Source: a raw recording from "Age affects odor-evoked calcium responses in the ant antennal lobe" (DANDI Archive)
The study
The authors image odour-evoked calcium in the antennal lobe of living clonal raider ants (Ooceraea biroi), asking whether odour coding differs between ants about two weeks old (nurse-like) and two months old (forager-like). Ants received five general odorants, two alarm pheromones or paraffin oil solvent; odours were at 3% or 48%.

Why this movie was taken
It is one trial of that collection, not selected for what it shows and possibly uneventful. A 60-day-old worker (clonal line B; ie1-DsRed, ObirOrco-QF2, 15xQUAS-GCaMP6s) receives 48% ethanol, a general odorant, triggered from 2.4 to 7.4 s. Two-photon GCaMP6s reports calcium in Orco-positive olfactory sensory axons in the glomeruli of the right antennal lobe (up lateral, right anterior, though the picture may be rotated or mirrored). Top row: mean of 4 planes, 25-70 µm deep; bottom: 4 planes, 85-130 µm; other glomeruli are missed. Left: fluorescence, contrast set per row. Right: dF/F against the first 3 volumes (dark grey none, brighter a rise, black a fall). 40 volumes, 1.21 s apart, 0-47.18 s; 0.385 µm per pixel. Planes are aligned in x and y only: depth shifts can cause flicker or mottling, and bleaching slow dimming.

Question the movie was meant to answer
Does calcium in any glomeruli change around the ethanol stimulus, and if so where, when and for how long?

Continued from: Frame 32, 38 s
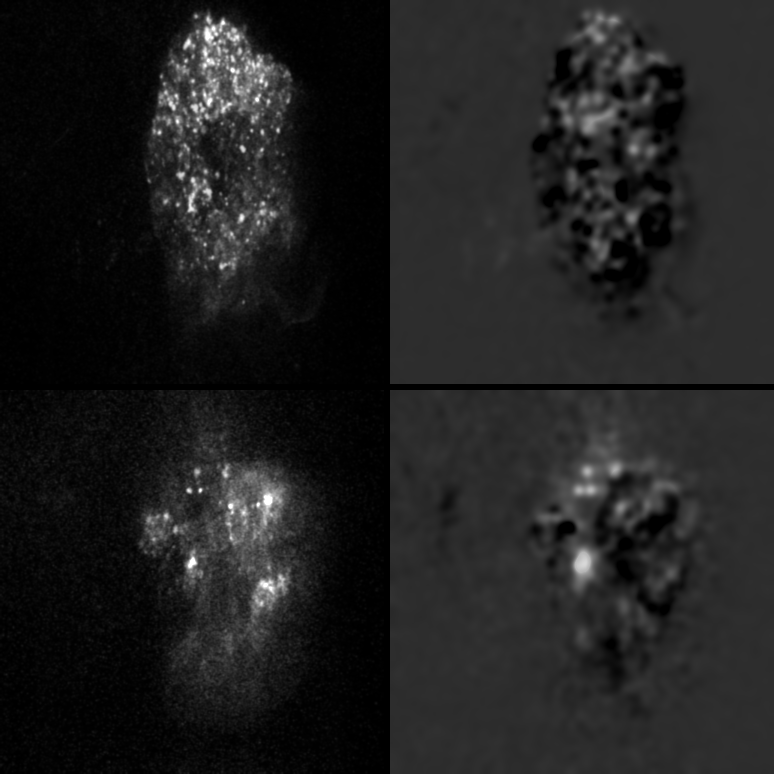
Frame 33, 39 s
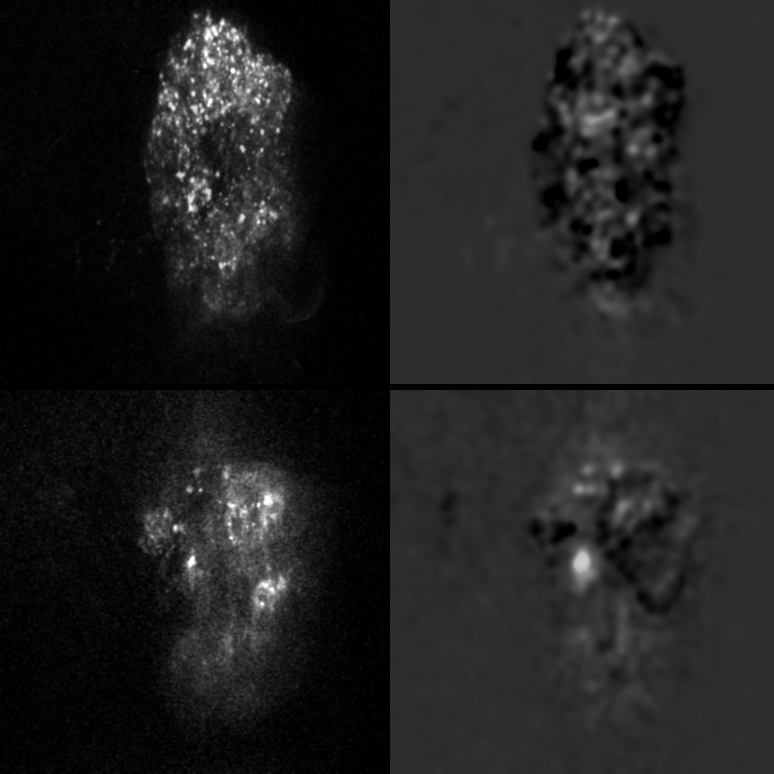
The deeper lobe has probably moved part of the way back toward its baseline position, while the small group of deep axons beside the isolated glomerulus keeps its strong signal. Between 38 and 39 s, the lateral puncta weaken, the paired rises and falls across the larger anterior glomeruli soften, and some of these glomeruli show clearer bright shells around dim cores again. This joint recovery of rises, falls and anatomy fits movement better than a change in calcium.

The deep spot barely changes, so the drift that strengthened the lateral puncta at 38 s does not control it. That makes sustained spontaneous calcium in a few terminals more plausible, although the persistent loss at the bright stalk beside the isolated glomerulus still allows a local displacement.

At the medial end, the deep fall recovers to slightly above baseline with faint lobes, as the shallow tissue rises weakly and diffusely. Both depths rise together, as they did at 5 s, but now about 31 s after the trigger ended and only about a quarter as strongly at each depth. Joint rises can therefore occur without odour, though this one does not match the size of the first.

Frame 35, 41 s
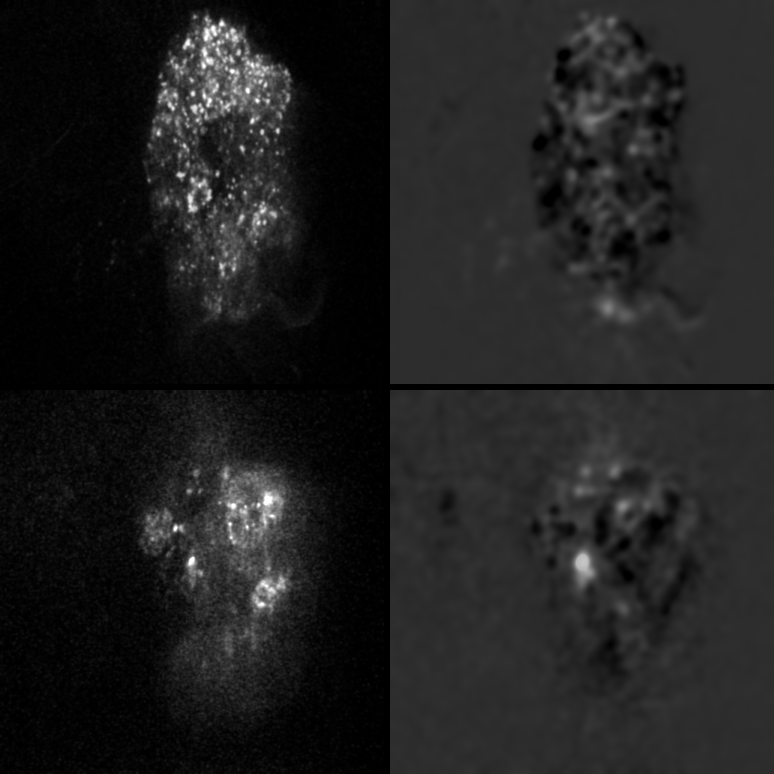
The medial antennal lobe repeats its exchange between depths at 41 s, over 33 s after the ethanol trigger ended, so movement remains likelier than an odour response in its axons. Little changes at 40 s. Within the next volume, the compact shallow patch brightens while the tissue beneath falls below baseline. A thin curved strand beyond the anterior-medial edge of the lobe slides about 1-2 µm away from it in the same step. The strand's own brightness hardly changes, and its dF/F gain on one edge comes with a fall on the other. This is displacement of tissue outside the glomeruli, seen in the same volume as the patch, and it supports the movement reading.

In the same step, shallow rises and falls soften and the isolated deep glomerulus loses part of its deficit, as if much of the lobe were nearer its baseline position. The deep spot beside it shrinks only slightly. Persisting through this partial recovery makes sustained calcium in those few terminals a little more plausible, but a lasting local shift is not excluded.

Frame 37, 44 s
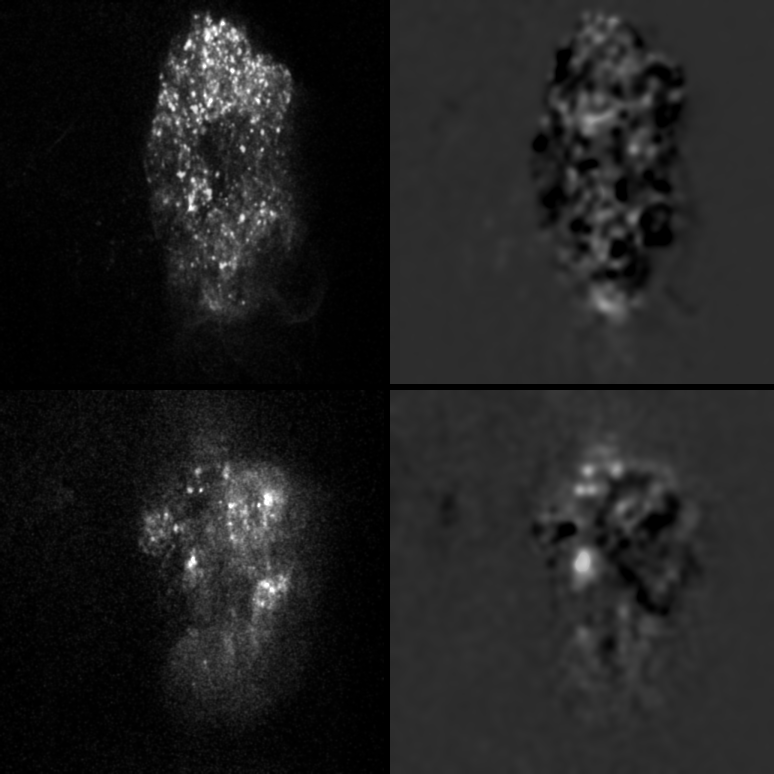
The antennal lobe is probably being displaced further from its baseline position again, about 36 s after the ethanol trigger ended, so the partial return at 41 s did not last. At 42 s the lateral deep puncta strengthen, the shallow mottling deepens and the dark oblique line across the deep glomeruli sharpens; all persist at 44 s. A shallow anterior glomerulus also falls below baseline and loses its ring, as expected if the planes leave its axon shell.

The medial patch behaves differently from before: it spreads and weakens at 42 s, then strengthens at 44 s with a changed outline, while the tissue beneath recovers to faint, lobed rises. Both depths are raised together at 44 s, the deep one only weakly, so simple exchange fails here; tilt, or some spontaneous calcium, could contribute. The curved strand slides back toward the lobe while the patch stays, so one rigid displacement does not govern both.

The deep spot persists, its cause still unresolved.

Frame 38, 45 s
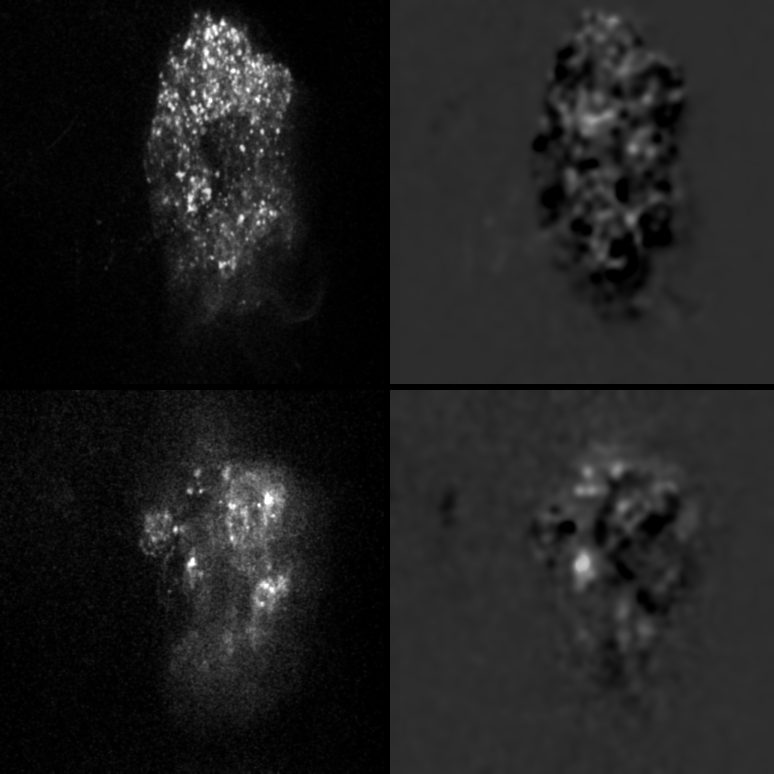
The medial end of the antennal lobe has probably left the imaged planes again, about 37 s after the ethanol trigger ended. Within one volume its compact shallow patch vanishes, all but a few of its terminals fade, and the surrounding tissue falls below baseline. The tissue beneath also drops, to slightly below baseline at its centre, with only faint lobes left. Calcium clearing from active axons could return a rise to baseline within a volume, but would not by itself push both depths below it. Joint rises at 44 s followed by joint losses fit tilt or deformation better than the simple exchange I first proposed.

Elsewhere, the lateral deep puncta weaken slightly, the dark oblique line breaks up, and a shallow posterior ring and a deep anterior shell become clearer, consistent with the planes cutting these glomeruli differently. The deep spot beside the isolated glomerulus dims a little but keeps most of its rise, so it does not follow the medial movement; sustained calcium and lasting local displacement both remain possible.

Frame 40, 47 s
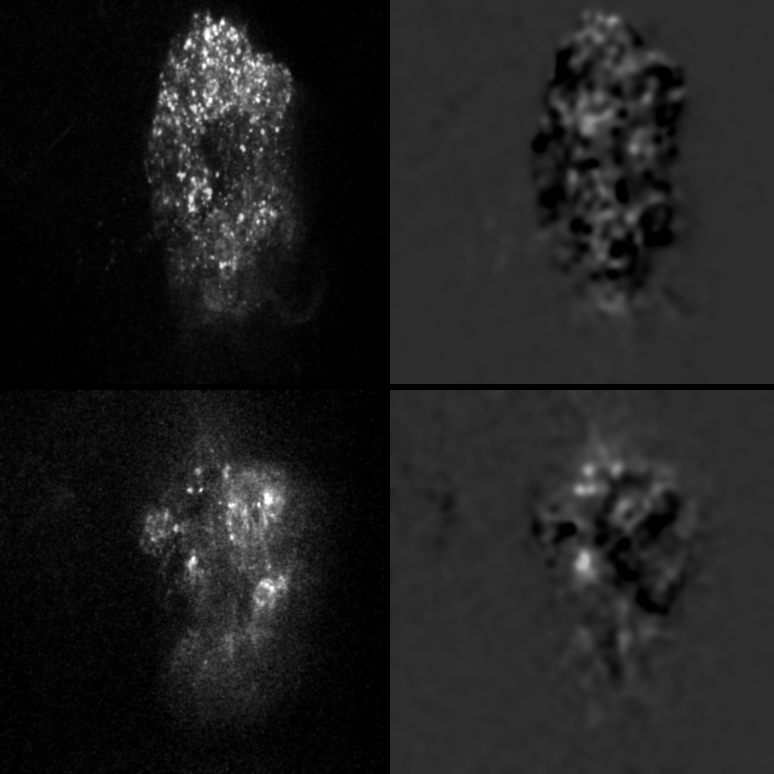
The medial end of the antennal lobe completes one more swing as the trial ends, almost 40 s after the ethanol trigger stopped. Its compact shallow glomerulus returns strongly at 46 s and has lost about half of that rise by 47 s, while the tissue beneath stays patchy and near baseline. GCaMP6s could fall this much in one volume, so the last swing alone cannot separate movement from brief axonal firing; the earlier drops below baseline make tilt or deformation likelier.

Deeper, the dark oblique line extends again and the isolated glomerulus loses more signal, as expected if that region is shifting too. The neighbouring deep spot dims slightly at 47 s but stays near 50%, its cause unresolved.

Over the whole trial, no glomerulus among those imaged shows a change that can confidently be tied to ethanol. The medial rise at 5 s remains the best candidate: it had suitable timing and was the largest of the trial at both depths. Its shallow part recurs many times without odour at up to about two-thirds of that size, but no later deep rise reaches half of the first. A response mixed with movement, one hidden by movement, or one in unsampled glomeruli cannot be excluded.

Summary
Olfactory sensory neurons carry odour signals from the antenna to antennal lobe glomeruli, where calcium entering their terminals drives transmitter release; GCaMP6s reports that calcium in Orco-positive axons. At rest (0 s), terminals form a dense punctate field in the shallower lobe and bright shells around dimmer cores deeper down. By 2 s, mixed rises and falls suggest that the tissue has shifted. At 5 s, during the ethanol trigger, a compact medial glomerulus (about 40% dF/F) and the tissue beneath it (about 13%) brighten together, the largest medial rise of the trial at either depth; the compact rise is nearly gone by 6 s. Smaller shallow rises return at 10, 17, 34, 36, 41, 44 and 46 s. Some coincide with a fall in the deep tissue, but over the trial the two depths do not alternate consistently, so tilt or deformation of the lobe probably causes most of them. Elsewhere, lasting paired rises and falls, with altered glomerular outlines, indicate displacement that partly reverses at 19, 39 and 41 s. A separate small group of deep axons brightens from 28 s, in steps to nearly 70% at 38 s, and stays raised to 47 s.

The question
This movie answers only partly. The medial rise at 5 s is the only candidate with suitable timing: at 3.6 s it was only slight in the shallow planes and absent below, and its compact part had largely faded by 6 s, although the broader rise beneath lasted to about 8.5 s. Shallow recurrences without ethanol, at up to two-thirds of its size, weaken it; no later deep rise reaches half of the first. In two other trials of this ant, with ethanol and with propionic acid, the medial end also brightens at both depths at 5 to 6 s. The event therefore seems linked to the stimulus, but not specific to ethanol. In the other ethanol trial the lobe jumps in the same volume, so odour-triggered movement could explain it as well as calcium. The deep spot starts about 20 s after the trigger ended, too late to attribute directly to ethanol. I therefore find no glomerulus with a confident, sustained ethanol response. A brief response mixed with movement, or one in unsampled glomeruli, remains possible; without a solvent trial from this ant, one recording cannot show that ethanol is ineffective.

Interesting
1. The small deep axon group beside the isolated glomerulus stays bright for almost 20 s and does not follow the medial swings, while tissue around it hardly changes. In this ant's other ethanol trial the same site brightens from about 13 s and stays bright; in the propionic acid trial it shows no comparable rise. Sustained calcium in those axons is now likelier than a local depth shift (moderate confidence), but its differing onset leaves spontaneous and delayed effects open. Imaging with a calcium-insensitive fluorophore in the same axons, or silencing antennal input, would separate them.

2. The medial end moves repeatedly and faster than the rest of the lobe. Muscle, haemolymph or gut pumping could drive it (movement fairly likely, source unknown). Faster volumes with simultaneous recording of body movements, and solvent trials, would test whether odour triggers it.

3. The curved strand beyond the anterior-medial edge slides about 1-2 µm away from the lobe at 41 s and back by 44 s, with little change in its own brightness. That is tissue movement rather than calcium (fairly confident), though its identity is unknown; tracing it in a dense stack would help.

